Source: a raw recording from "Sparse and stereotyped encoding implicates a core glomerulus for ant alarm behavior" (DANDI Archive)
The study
The authors image odour-evoked calcium signals in the antennal lobe, the first smell centre of the brain, in living clonal raider ants (Ooceraea biroi). They ask how alarm pheromones are represented across its glomeruli and how alike this is between individuals.

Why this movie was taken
It is one of many recordings with alarm pheromones, general odorants or a paraffin oil control; this one belongs to the general odorant set. A 60-day-old worker was given 48% ethanol from 2.3 to 7.3 s. Olfactory sensory neurons express GCaMP6s (Orco-QF2 driver), brighter when calcium rises. Right antennal lobe, two-photon; up is lateral, right is anterior, though the picture may be rotated or mirrored. Left panel: fluorescence, dim planes brightened. Right panel: rise over the first two volumes, black 0% or less to white +150%; falls are not shown. Each frame is a maximum projection of 8 of 33 planes (35-140 µm deep, 15 µm apart), so depth is lost. 40 volumes, 0.83 per second, 0-47.18 s; 0.385 µm per pixel. Sideways shifts were cancelled in each plane; depth drift and bleaching were not corrected. Movement can give speckle, patches or bright edges on the right.

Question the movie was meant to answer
Does calcium in the antennal lobe change with ethanol, and if so where and when?

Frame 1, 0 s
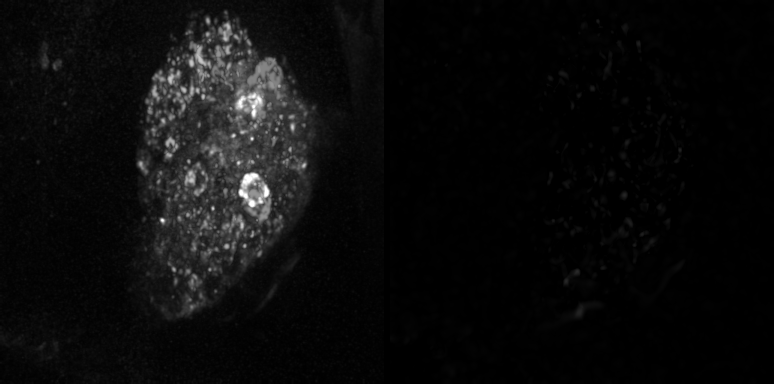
The filmed tissue is the right antennal lobe of a living worker, where axons of olfactory sensory neurons arrive from the antenna and end in glomeruli. In ants generally, neurons expressing the same odorant receptor converge on one or a few glomeruli, and clonal raider ants have roughly 500 of them. An odorant opens receptor-Orco channels in the antenna, spikes travel down the axons, and calcium enters the terminals, driving transmitter release onto projection neurons and local interneurons. Because GCaMP6s sits in the Orco neurons, the signal reports this sensory input, not the lobe's output. Ethanol, a small general odorant, will test which input channels respond, where, and for how long.

For now the lobe is at rest, 2.3 s before odour. Its terminals form a dense, granular neuropil, with a few bright, ring-like glomeruli whose terminals seem to lie mostly around a dimmer core. Their brightness probably reflects more GCaMP6s, denser terminals or higher resting calcium; one image cannot separate these, and it does not show an odour response. The response map is almost empty, partly because this volume belongs to its own baseline. The faint specks and edge streaks fit noise or slight movement better than glomerular activity.

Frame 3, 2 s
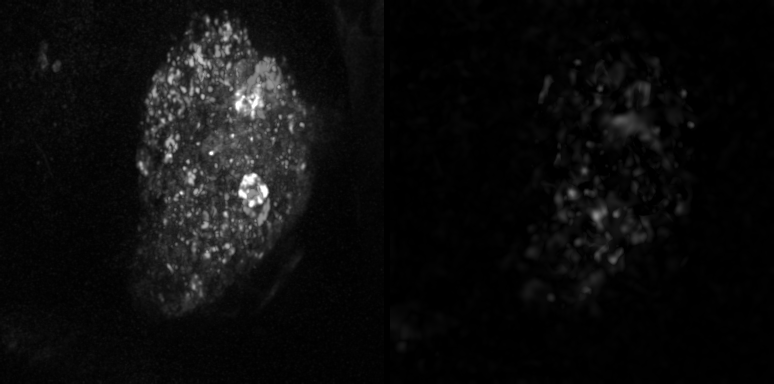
The lobe began shifting in depth before ethanol arrived, and no odour response can yet be picked out. In the second baseline volume, at about 1.2 s, the ring-like glomerulus across from the large bright one had already loosened into a cluster. It stays loose in this third volume, which starts at about 2.4 s, barely after odour onset. The upper bright glomerulus gains extra terminal clumps and many small puncta are rearranged, while the large bright glomerulus keeps its closed ring. Ethanol cannot have started this movement; muscle contraction or haemolymph pulsation probably did.

The response map gains weak patches, one diffuse near the upper bright glomerulus and others scattered through the medial half. Faint patches also appear outside the lobe, which favours movement of the brain over calcium entering terminals. Early calcium entry in a few glomeruli cannot be excluded. A true response should persist or grow in fixed, glomerulus-sized places while the surrounding anatomy stays the same.

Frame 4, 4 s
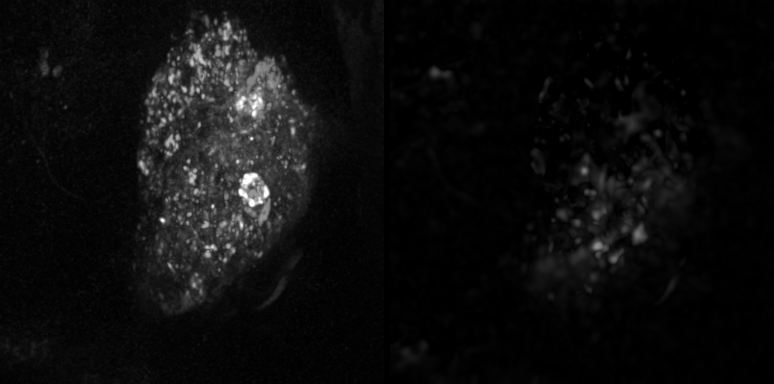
The lobe is now over a second into the ethanol pulse, and any rise in terminal calcium is weak and still mixed with movement. The response map gathers more strongly in the medial half of the lobe, if the stated orientation holds. A few small patches there persist from the last frame, two compact ones are new near the medial end, and faint diffuse signal appears toward one margin. Persistence in fixed places is what glomeruli driven by a small set of receptor types would produce, so these are candidates for ethanol input.

A lasting depth shift would also persist, however. The ring-like glomerulus across from the large bright one is still a loose cluster, so the lobe has not come back to its first depth, and the curved structure outside the lobe brightens along with specks well away from it. The diffuse patch near the upper bright glomerulus has faded rather than grown, which weakens its case as an odour response. Neither bright glomerulus shows a clear rise as a whole, and the densely packed terminals at the lateral end stay quiet.

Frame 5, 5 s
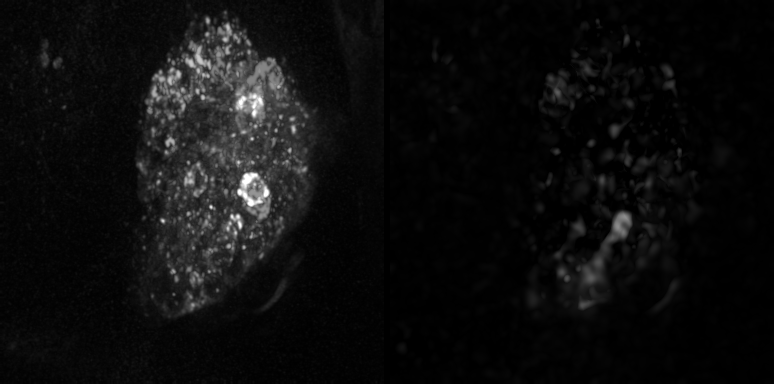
The lobe makes its largest step in depth so far about 2.5 s into the ethanol pulse, and two candidate inputs appear with it. At the lateral end, the densely packed terminals that stayed quiet until now begin to rise together, by about 16% on the response map. Calcium entering the terminals of one or two receptor types would do this.

The stronger signal lies just medial to the large bright glomerulus, where a compact, glomerulus-sized patch has appeared and a small cluster of terminals has brightened in the neuropil. A paler band runs from it toward the medial end. Calcium rising in one glomerulus and its incoming axons could give this shape, but so could a glomerulus and axon bundle moving into the imaged planes. The second is likelier here, because the ring-like glomerulus across from the large bright one regains its ring at the same step, many puncta are rearranged, and the structure outside the lobe still registers. Most of the compact patches I called candidates at 4 s have faded during continuing odour, so they were probably movement. The large bright glomerulus again shows no clear rise.

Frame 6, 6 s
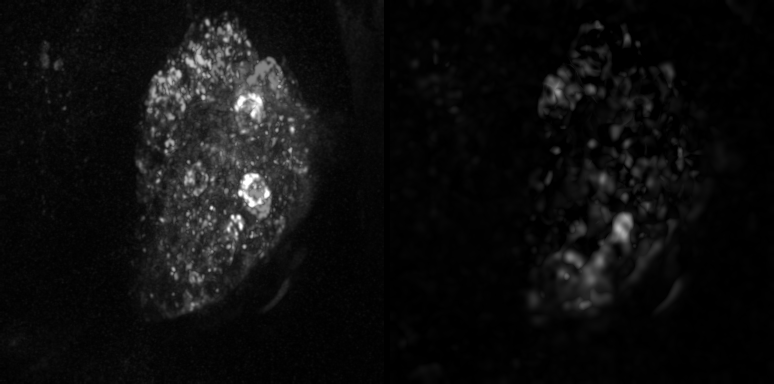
Both candidate inputs strengthen 3.7 s into the ethanol pulse. The densely packed terminals at the lateral end roughly double their rise, to about 31% on the response map, in the same place and over an area about the size of one glomerulus. The same puncta grow brighter there, as continued calcium entry would make them, although displacement of such bright terminals could add to it.

The patch medial to the large bright glomerulus also keeps its place and grows by about a quarter, and its terminal cluster stays bright. The paler band toward the medial end broadens, and a curved patch appears beside it, perhaps a second glomerulus with terminals around its rim.

The lobe is still moving, however. The upper bright glomerulus opens into a horseshoe, a streak follows the lobe's margin, and the structure outside the lobe changes shape. Keeping its place is therefore not enough to show that either patch is calcium, since the displacement lasts too. The large bright glomerulus remains without a clear rise. A fall after odour ends at 7.3 s, without a matching change in anatomy, would favour calcium.

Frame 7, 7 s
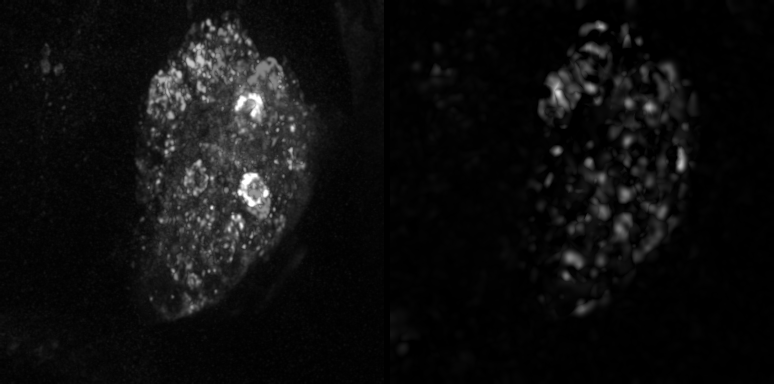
The two candidate inputs separate as the ethanol ends. This volume starts at about 7.26 s and is collected almost entirely after odour offset. The densely packed terminals at the lateral end reach their strongest rise so far, about 42% on the response map, still in the same place. Receptor neurons firing through the pulse, with calcium building up in their terminals, would peak about now.

The patch medial to the large bright glomerulus instead falls by about half and breaks up, and most of the pale band beside it disappears. The curved structure outside the lobe fades at the same moment, so a change of depth explains this loss at least as well as calcium clearing.

Small patches also appear across the lobe, one sharp at its margin, and compact spots rise on both limbs of the horseshoe-shaped upper bright glomerulus. Those spots could be rim terminals responding to ethanol, but the widespread scatter suits rearranged terminals better than many inputs activating at once. The curved medial patch persists, and the large bright glomerulus still shows no clear rise.

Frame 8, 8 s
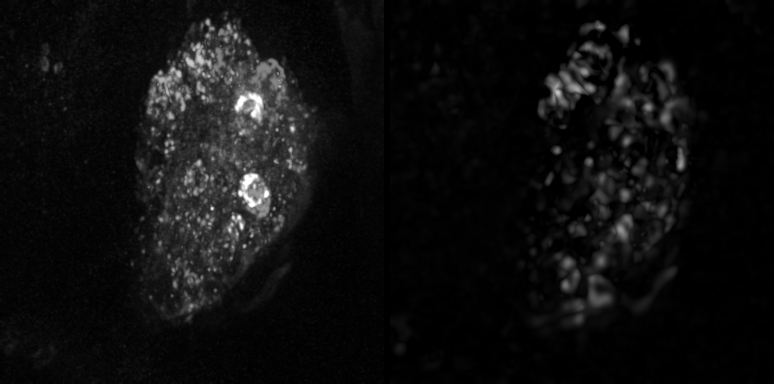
The lobe stays near its displaced depth about 1.2 s after the ethanol ended, and the lateral candidate begins to fade. The densely packed terminals at the lateral end remain strongly raised, at about 39% on the response map against 42% before. Little of the anatomy changes over this step, so the small loss could be calcium starting to clear.

The patch medial to the large bright glomerulus strengthens again with no odour present, just as the curved structure outside the lobe reappears. Ethanol lingering at the antenna or an off-response could revive calcium entry, but neither would brighten a structure beyond the neuropil, so the medial edge of the lobe has probably wobbled.

The medial end gains a hollow, glomerulus-sized patch, while the neighbouring curved patch breaks into a different shape. Both probably reflect new slices through terminals around glomerular rims, although a late response in one glomerulus remains possible. The sharp marginal patch stays, as a lasting displacement would leave it. The large bright glomerulus still shows no clear rise as a whole.

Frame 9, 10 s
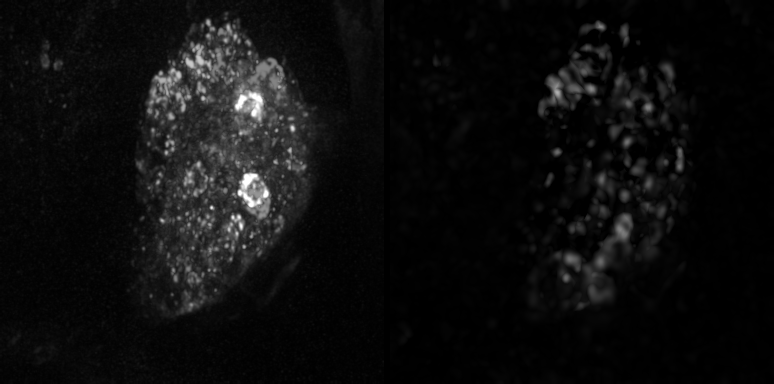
The lateral candidate keeps fading about 2.4 s after ethanol ended, while the lobe itself hardly moves. The densely packed terminals at the lateral end fall to about 32% on the response map, from 42% at odour offset, and their puncta keep the same arrangement. Terminals clearing calcium as receptor firing winds down would give this gradual loss in a fixed place.

The patch medial to the large bright glomerulus behaves differently. It holds its strength and rounds into a small ring, and the pale band running from it to the medial end returns, while the structure outside the lobe almost disappears from the response map. At 8 s I tied the patch closely to that structure, and the link is looser here. Receptor neurons still firing to lingering ethanol could sustain the patch, but so could a lobe held at one displaced depth.

The outside structure is displaced in the fluorescence rather than lost, and the hollow medial patch dissolves into diffuse signal. The marginal patch persists, slightly weaker, as displaced terminals would leave it. The large bright glomerulus still shows no clear rise.

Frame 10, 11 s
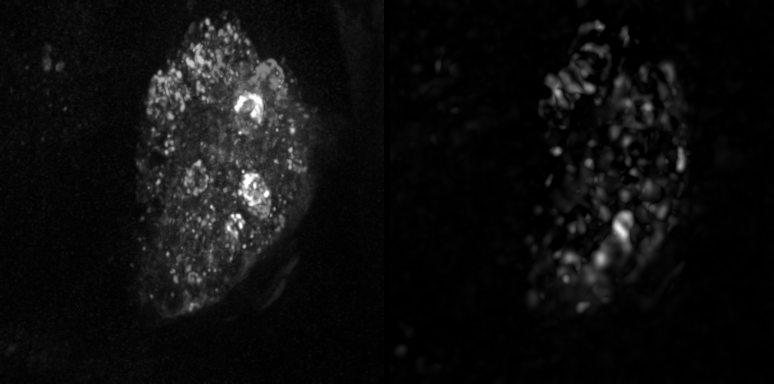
The two candidate inputs move in opposite directions about 3.6 s after ethanol ended, as the lobe shifts further from its starting depth. The densely packed terminals at the lateral end go on fading, to about 28% on the response map, so their decline continues through a depth change that strengthens other patches.

The patch medial to the large bright glomerulus instead reaches its strongest level so far. Its terminal cluster has become brighter and more compact in the neuropil, and a spot in the adjoining pale band strengthens too. A late rise in one glomerulus, from lingering ethanol or firing after odour offset, could do this. However, faint streaks return at the medial margin and along the structure outside the lobe, the ring-like glomerulus across from the large bright one sharpens, and many medial puncta disappear, so new slices of tissue probably explain much of the gain. A patch that peaks this long after the pulse, together with such a step, is weak evidence for ethanol input. The large bright glomerulus still shows no clear rise as a whole.

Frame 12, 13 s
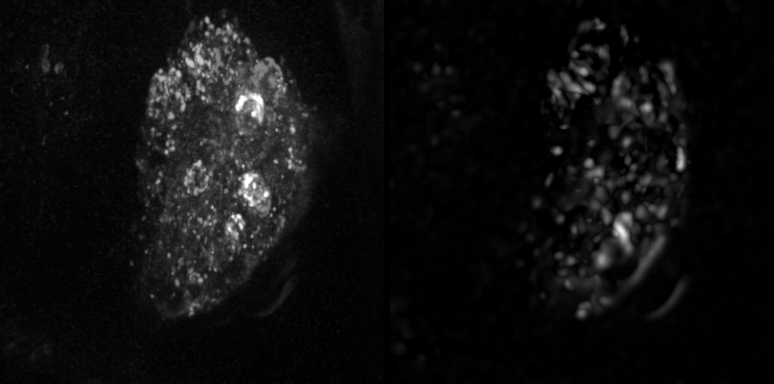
The lobe lies furthest from its starting anatomy about 6 s after the ethanol ended, yet the lateral candidate has fallen to about half its peak. The densely packed terminals at the lateral end are down to about 22% on the response map, so their signal does not simply grow with displacement. Slow clearance of calcium, or receptor neurons still firing weakly to lingering ethanol, would fit.

The patch medial to the large bright glomerulus weakens only slightly. It narrows into an oblique stripe while its terminal cluster stays distinct in the neuropil, which suits terminals sliding into new planes better than a glomerulus emptying evenly. A long streak builds along the medial margin over two volumes, and the curved structure outside the lobe returns beside it in a changed shape. Calcium in Orco terminals would not light both together.

The ring-like glomerulus across from the large bright one shows a small rise along its rim that peaks at about 12 s and is already weaker. A late response or spontaneous firing is possible, but so brief and partial a rise is weak evidence. The large bright glomerulus still shows no clear rise as a whole.

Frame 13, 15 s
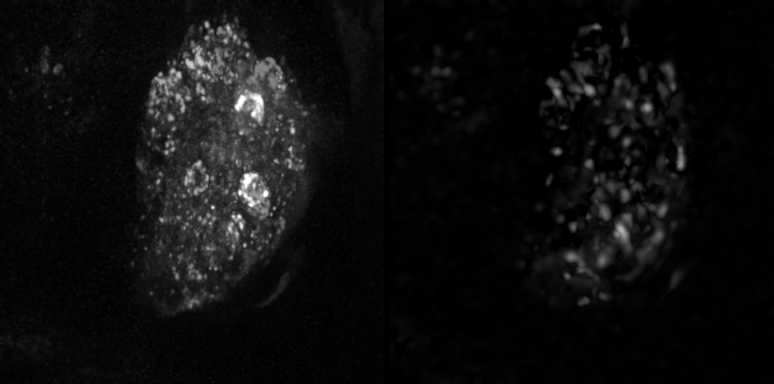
The lobe starts back toward its earlier depth about 7 s after the ethanol ended, and the two candidates now fade together. The patch medial to the large bright glomerulus dims by about a third while keeping its oblique shape, and its terminal cluster becomes less distinct in the neuropil. Terminals clearing calcium could do both, but a cluster sliding partly out of the imaged planes fits the timing better. The densely packed terminals at the lateral end continue the slower decline they have followed since 8 s, to about 19% on the response map.

Movement is clear near the medial margin: the streak breaks into a broader, patchy band, and the structure outside the lobe shortens and shifts. The upper bright glomerulus keeps the horseshoe it has shown since 6 s. A curved patch reappears at the medial end, probably terminals returning to view, although late activity there cannot be excluded. The small marginal spots persist, which fits lasting displacement. The large bright glomerulus still shows no clear rise as a whole.

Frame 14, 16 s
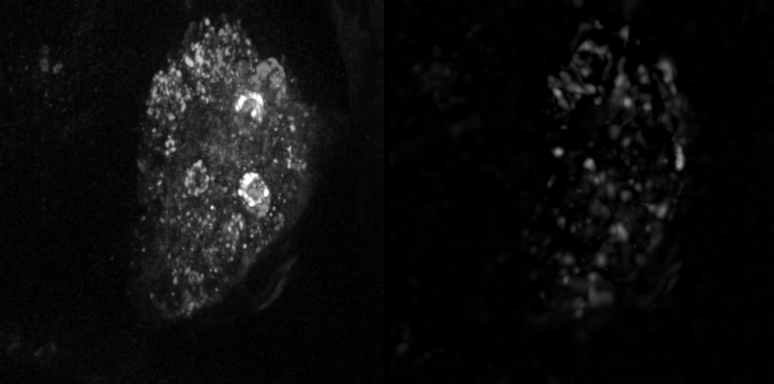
The lobe moves further back toward its earlier depth more than 8 s after the ethanol ended, and the medial candidate fades with it. The patch medial to the large bright glomerulus loses over 40% of its signal in one volume, shrinking from an oblique stripe to a small, dimmer blob, and its terminal cluster loosens among scattered puncta. The curved band toward the medial margin and many small patches weaken over the same interval, so this is not clearance confined to one glomerulus.

The densely packed terminals at the lateral end lose signal more gradually, to about 15% on the response map, in line with a slow decay that began soon after odour offset.

The large bright glomerulus now shows a more complete, beaded ring of terminals, and the structure outside the lobe lengthens and looks double, both signs of a changed depth. The upper bright glomerulus is still a horseshoe. At the medial end, the curved patch gives way to a diffuse one, probably another slice. The sharp marginal patch persists, and the large bright glomerulus still lacks a clear overall rise.

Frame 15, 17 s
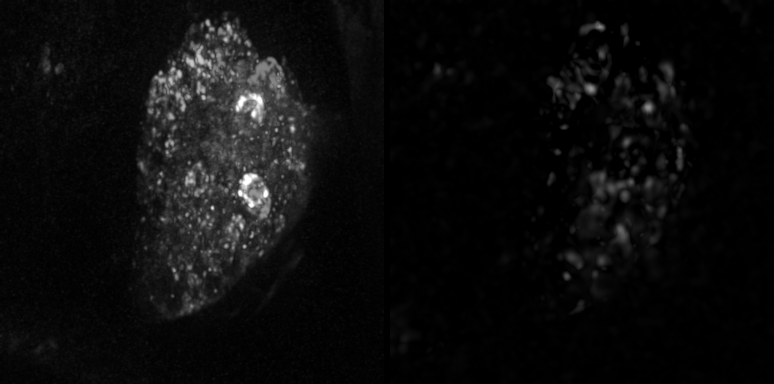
The lobe keeps drifting back toward its earlier depth nearly 10 s after the ethanol ended, and signal drains from most of it. The densely packed terminals at the lateral end are down to about 11% on the response map, a quarter of their peak, and the sharp marginal patch loses about half its strength. The patch medial to the large bright glomerulus fades only a little more and lengthens slightly.

Diffuse signal spreads between the large bright glomerulus and the ring-like one across from it. A late calcium rise in several glomeruli is possible, but the ring-like glomerulus keeps its ring and shows no rise of its own, so a new slice of the neuropil between them is likelier. Both the diffuse medial-end patch and the structure outside the lobe nearly disappear, again pointing to movement.

One limb of the upper bright glomerulus keeps a compact spot, too local to show the whole glomerulus responding. The large bright glomerulus still lacks a clear overall rise.

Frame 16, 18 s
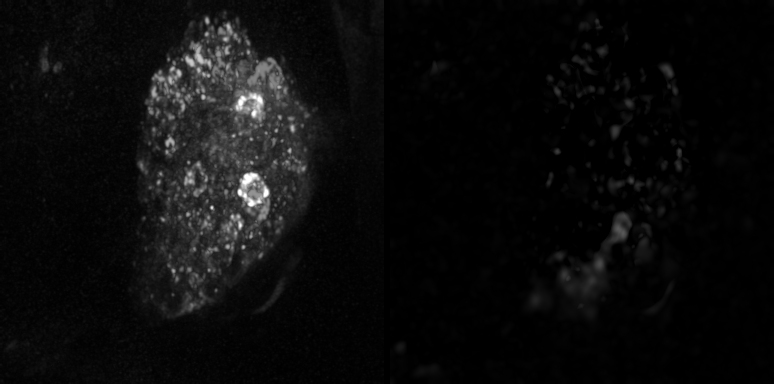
The lobe has swung back close to the depth it held at 5 s, and this separates the two candidate inputs about 11 s after the odour ended. The patch medial to the large bright glomerulus widens into a rounded, glomerulus-sized shape with a slightly dimmer core, and the pale band again joins it to diffuse signal at the medial end, much as at 5 s. Allowing for the general dimming of the lobe, its terminal cluster is nearly as bright as it was during ethanol. The patch and band therefore look mostly like anatomy that returns with depth, although spontaneous firing could add to them.

The densely packed terminals at the lateral end do not return with it. At this matching depth they are raised by only about 4% on the response map, against 16% at 5 s and 42% at odour offset. That is what a real ethanol response, now almost fully decayed, should look like.

The structure outside the lobe reappears, and the compact spot on the upper bright glomerulus fades. The large bright glomerulus still lacks a clear overall rise.

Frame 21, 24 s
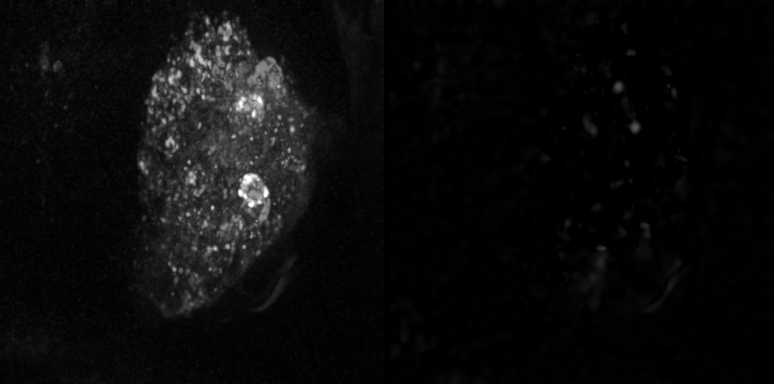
The patch medial to the large bright glomerulus is lost in a single volume about 12 s after the ethanol ended. The rounded patch and its pale band collapse together by 19 s. GCaMP6s could dim this fast only in part, so the cluster and band probably slid out of the imaged planes. The densely packed terminals at the lateral end have now returned to baseline, completing a decline spread over some 12 s.

Around 22 s many patches flash across the lobe and its medial margin for one volume. The medial patch comes back among them, just as the ring-like glomerulus across from the large bright one regains its ring, and both go again by 23 s. The lateral terminals rise only slightly at this jolt, so the same kind of movement does not recreate their earlier signal.

By 24 s only faint remnants are left. Two compact spots beside the upper bright glomerulus persist, but they are smaller than a glomerulus and more likely displaced terminals than late input. The large bright glomerulus still lacks a clear overall rise.

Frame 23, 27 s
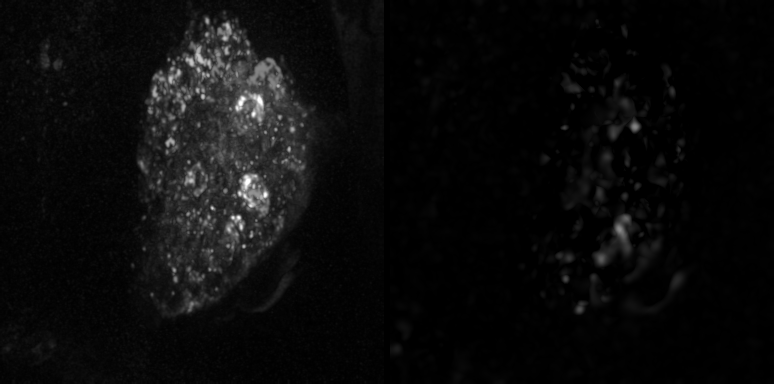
The lobe has probably returned close to its starting depth and then jumped away again, and the supposed medial input returns with the jump about 19 s after the odour ended. At 25 s the response map is nearly empty, and the large bright glomerulus shows a closed ring. One volume later, the patch medial to it reappears as a hooked stripe with its pale band, and its small terminal cluster is distinct again in the neuropil.

Spontaneous firing could raise calcium there this quickly, but it would not rearrange the anatomy. At the same step, the ring-like glomerulus across from the large bright one regains its ring, the upper bright one opens into a horseshoe, and the large bright one becomes a mottled cluster. Patch and ring returned together at 22 s too, so depth explains the patch better than ethanol does. The densely packed terminals at the lateral end stay near baseline through the jump, which sets their earlier rise apart. Of the two compact spots beside the upper glomerulus, one disappears, as a displaced terminal would.

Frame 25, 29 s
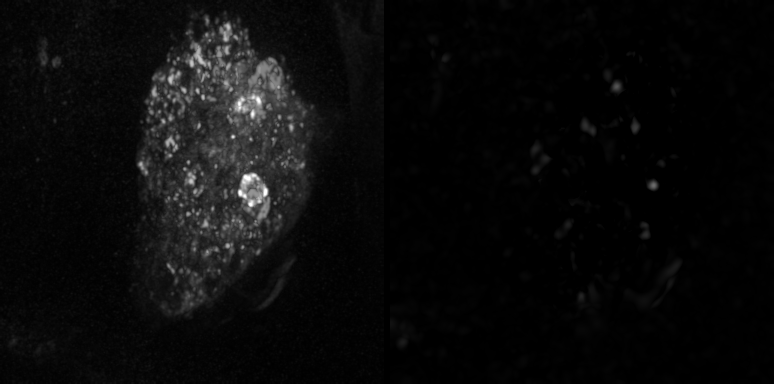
The lobe has probably swung back near its baseline depth about 22 s after the ethanol ended, and nearly all of the apparent activity leaves with the swing. The patch medial to the large bright glomerulus dims and narrows by 28 s, while patches flare along the lobe's margin. One volume later patch, band and marginal signal are almost gone, and the patch's terminal cluster can no longer be picked out in the neuropil. Terminals clearing calcium could dim, but the anatomy changes too: the large bright glomerulus tightens into a closed, beaded ring with a short tail, and the ring-like one across from it sharpens at 28 s, then loosens into a cluster.

The near-empty map at 25 s thus recurs with the same closed ring, strengthening the depth explanation. A sharp spot now sits at the large bright glomerulus's rim, but it is far smaller than the glomerulus and probably marks displaced terminals. The spot beside the upper bright glomerulus persists, weaker.

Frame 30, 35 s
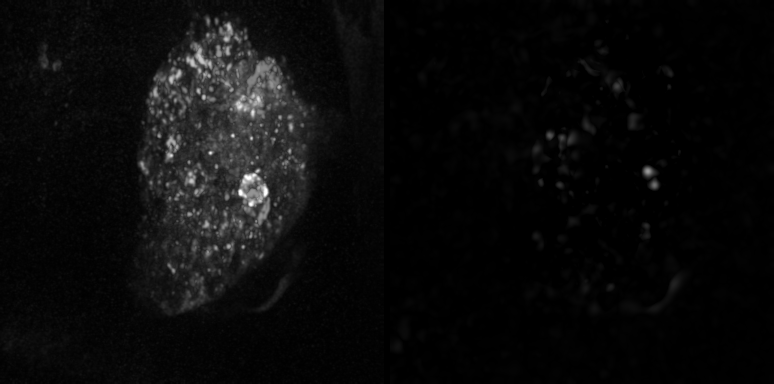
The lobe briefly jolts, probably in depth, about 23 s after the ethanol ended, then settles with no sign of sustained odour input. At 30 s the patch medial to the large bright glomerulus, its pale band and the medial-end signal return together; nearly all of it is gone a volume later. The large bright glomerulus stays an almost closed ring meanwhile, so the link I drew at 29 s between that ring and a near-empty map was too strict. A spontaneous burst in those axons is possible, but the structure outside the lobe dims in the map at the same step. Planes are scanned one after another, so a short jolt could displace only some of them.

From 31 s the anatomy changes more slowly. Small patches gather near the posterior margin, and a second spot joins the persistent one at the large bright glomerulus's rim by 35 s. Local calcium in a few terminals could do this, but slight drift of such a bright rim is likelier. The glomerulus as a whole still shows no clear rise.

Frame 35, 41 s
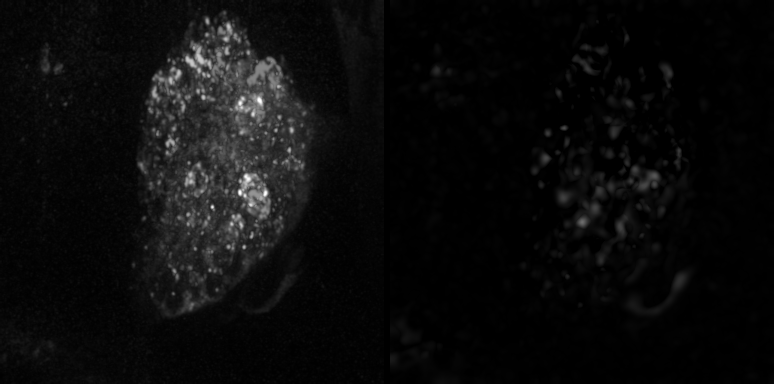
The lobe drifts a little further in one direction by about 39 s, then makes its largest single jump of the recording about 34 s after the ethanol ended. Diffuse patches flare across its medial half for one volume at 36 s and vanish by 38 s, while the structure outside the lobe changes shape and back. A burst in many receptor neurons is less likely than movement. At 39-40 s the upper bright glomerulus loosens into small clumps, the smooth patch beside it brightens, and the site of the medial candidate is at its dimmest, so the lobe lies on the opposite side of its starting depth from where it was during the pulse.

At 41 s the patches return more strongly as the anatomy rearranges: the ring-like glomerulus across from the large bright one regains its ring, and terminals at the medial end outline rounded, dim spaces, probably glomerular cores. The candidate medial cluster also reappears, with only a faint curved rise, again tying it to depth. The lateral terminals stay at baseline.

The two rim spots on the large bright glomerulus last several volumes, one fading by 40 s, then give way to a mottled patch over part of it. Displaced terminals explain this better than late odour input.

